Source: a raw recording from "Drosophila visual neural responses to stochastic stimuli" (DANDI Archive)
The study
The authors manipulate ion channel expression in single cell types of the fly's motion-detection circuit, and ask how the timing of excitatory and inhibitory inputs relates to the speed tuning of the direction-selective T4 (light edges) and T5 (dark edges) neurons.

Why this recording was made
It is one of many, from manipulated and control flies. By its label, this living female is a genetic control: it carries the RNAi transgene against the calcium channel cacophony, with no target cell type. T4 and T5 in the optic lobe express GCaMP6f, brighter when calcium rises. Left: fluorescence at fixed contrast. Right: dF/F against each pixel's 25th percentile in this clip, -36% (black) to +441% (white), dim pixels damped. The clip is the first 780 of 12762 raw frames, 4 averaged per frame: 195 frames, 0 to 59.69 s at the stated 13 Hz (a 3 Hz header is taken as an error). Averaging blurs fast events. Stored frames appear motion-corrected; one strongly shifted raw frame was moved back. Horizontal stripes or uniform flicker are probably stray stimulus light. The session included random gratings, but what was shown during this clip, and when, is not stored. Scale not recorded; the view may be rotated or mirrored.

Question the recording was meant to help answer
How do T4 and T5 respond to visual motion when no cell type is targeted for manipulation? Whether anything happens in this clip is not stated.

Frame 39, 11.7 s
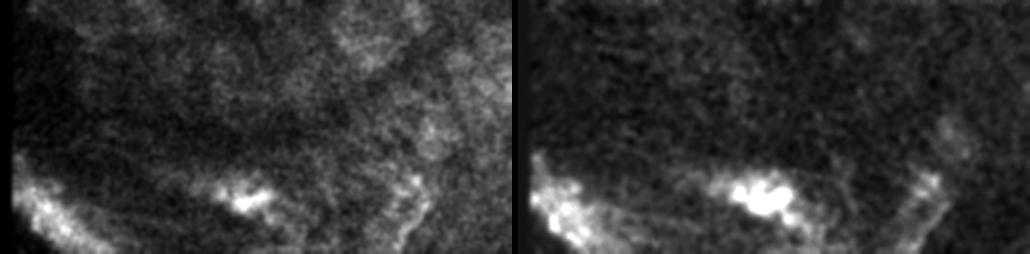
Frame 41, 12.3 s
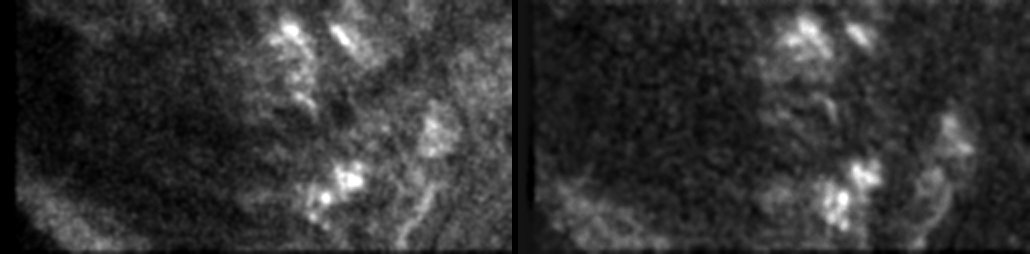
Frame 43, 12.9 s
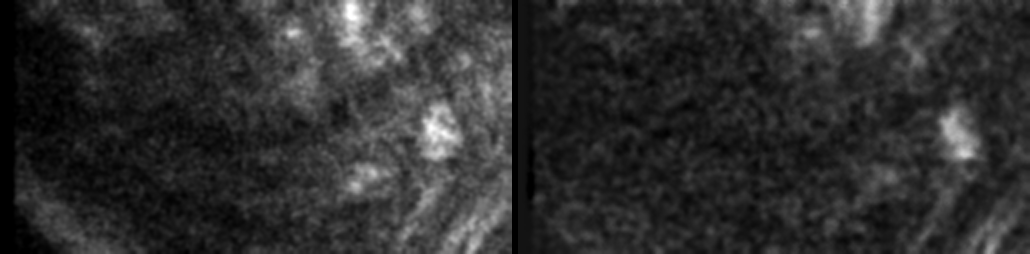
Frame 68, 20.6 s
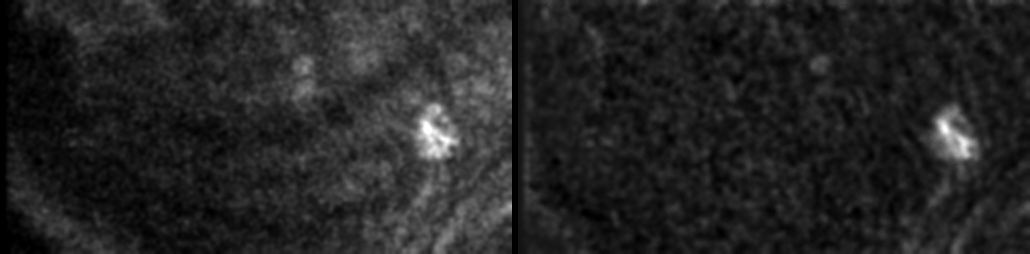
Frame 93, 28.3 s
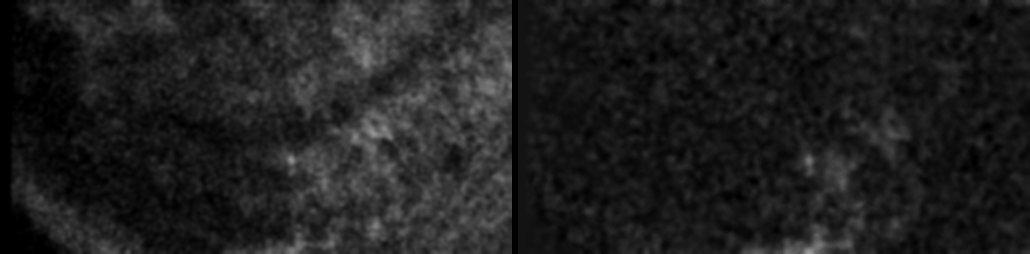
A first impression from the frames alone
The tissue-edge territory flares at the same front position in opposite sweeps, and only in the bouts where diffuse light rises. Seen: the tissue edge is very bright at 11.7 s and 35.1 s. The lower front travels away from the edge in the first bout and toward it in the second, yet its core lies at nearly the same place, about mid-strip, at both flares. A hooked process on the far side appears at both moments too. No such flare is visible in the sampled frames of the 23-25 s and 46-48 s bouts, where the notes report falling diffuse light; at 57.8 s the edge begins to rise. Known: dendrites of all T4 direction subtypes mix in the medulla, while axons sort by direction in the lobula plate. Inference: this territory may hold T4 dendrites or their neurites, so it would respond to light edges at one visual position whatever their direction, whereas each strip responds to one direction. The notes treated the flare only as another T4/T5 territory or movement. It could give an internal polarity label in a recording where T4 and T5 are otherwise mixed.

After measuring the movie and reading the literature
Edge of fly brain tissue answers light only
In one fly whose light-edge and dark-edge motion cells glow together, a band at the edge of the image lit up in both complete sweeps that brightened the scene, one in each of two opposite directions, and hardly at all in two darkening sweeps, as expected if it holds the input branches of the light-edge cells.

What could not be tested comes first. There is no stimulus log, anatomy stack, T4-only line or calcium-insensitive channel, and only two complete light and two dark sweeps in one main fly. The claim that the edge flares only at one front position came out against the reader: all three rising-light bouts open with a smaller edge bump (dF/F 1.06, 0.52, 0.80), and the 57.8 s rise is that bump, fading by 59 s. The agreement of front position at the two flares, about 30 pixels, has a chance probability of 0.23. The hooked process is light-preferring, not light-only.

What stands is polarity. T4 cells answer moving light edges and T5 cells dark edges. Their axons are sorted by direction in the lobula plate, while T4 dendrites sit in the innermost medulla. Diffuse light rises at about 9-11 and 33-36 s and falls at about 23-25 and 46-50 s, which I take as light and dark sweeps. The edge band flared in 2 of 2 light sweeps (2.90, 2.62) and 0 of 2 dark sweeps (0.11, 0.07; quiet maximum 0.06). All eight edge segments agree, with a small dark signal up to 0.36 nearest the strips. The lower strips are the positive control: one answers the first light and dark sweeps, the other the second pair. When dark fronts crossed the matching strip positions the edge stayed near baseline.

The two light fronts ran in opposite directions, +179 and -177 pixels per second, and the order of peaks along the edge reversed with them. Each direction was seen once, and the spread of peak times is about one averaged frame, so order is supported but speed is not.

Shifts of 4 pixels change the band by 13% at most, and stray light is far too small. Averaging or display scaling could not make flares of this size; the excerpt limits the count.

In other flies, a light-dominated outer territory appears in 3 of 5: clear in the CT1 RNAi fly, fair in the Mi1 control, weak in one cac control. The other two have no such band in view.

The best account, about 80% likely, is T4 dendrites in medulla layer 10 with T4 fibres crossing beside them. Cell-body fibres remain possible. Every part is established: dendrite position, ON selectivity, chiasm path, mixed subtypes. The source paper could not be opened. The first reader's inference is probably right, but ordinary; what is left is a possible polarity marker and an unexplained early bump.

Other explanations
1. T4 cell bodies or cell-body fibres instead of dendrites: about 12%. Same polarity; the bright, ordered band favours neuropil, but anatomy is not stored.
2. Movement or focus change: about 3%. A 4 px shift of the median image changes the band by 13% at most, versus 250-295%; shifts at the flares are about 1 px or less. Axial movement cannot be tested here; a reversing peak order argues against it.
3. Stray stimulus light: under 2%. Diffuse step about 20-25 raw units lasting over 10 s; flare about 800 units, 2-3 averaged frames above half height, present after subtraction.
4. Lobula plate layer or T5 territory: about 3%. Those regions answer dark bouts.
5. Dark sweeps missing the edge's visual position: about 2%. Dark fronts crossed the matching strip positions with the edge at -0.04 to 0.12, assuming strip and edge share a map.
Processing: averaging 4 raw frames cannot create a flare over 2-3 stored frames, but limits timing to 0.31 s. The dF/F baseline is shared by light and dark bouts, and the effect is present in the fluorescence panel, so display scaling cannot create it. The excerpt limits the count to two light and two dark sweeps.
Early bump: another light edge or screen region, or out-of-plane T4 signal; undecided.

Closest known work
Nearest: PMC7069908 (opened), review of Maisak 2013: T4 respond to ON edges, T5 to OFF edges, one direction per lobula plate layer. Same polarity and layer rules; the passages read show polarity from T4- or T5-specific lines, not from a dendrite territory in a mixed line.
PMC13096777 (opened): calcium imaging of T4c dendrites in the medulla; overlap of T4 subtypes makes single-subtype signals hard to isolate. Same compartment; uses gratings and restricted expression.
PMC6797552 (opened): second chiasm anatomy, fits the thin processes and wave order; no physiology.
PMC5582866 (opened): T4/T5 dendrite locations and direction layers.
PMC8371135 (opened): T5 dendrites imaged in lobula, the OFF counterpart.
PMC13211874 (opened) and PMC5047565 (opened): lobula plate axon terminal imaging; no such edge territory in passages read.
Left as new: only the practical use as a polarity marker in unlabelled archive recordings, and the unexplained early bump.

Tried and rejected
Front position coincidence as proof: rejected, chance 0.23. Edge lag behind strips: 30 px is about 0.08 s, below one averaged frame. Early bump as a defocused copy of the flare: inconclusive (texture correlation 0.33; texture CV 0.17 early, 0.11 flare). Strictly zero dark response: rejected, 0.03-0.36 by segment against a quiet maximum of 0.06 for the whole band. Polarity from dimmest-pixel traces in other movies: spoiled by jumps and black margins in several. Wave reversal in rec_15982728: image jumps around frame 40; peaks at frames 40 and 113-114 do not settle an order.

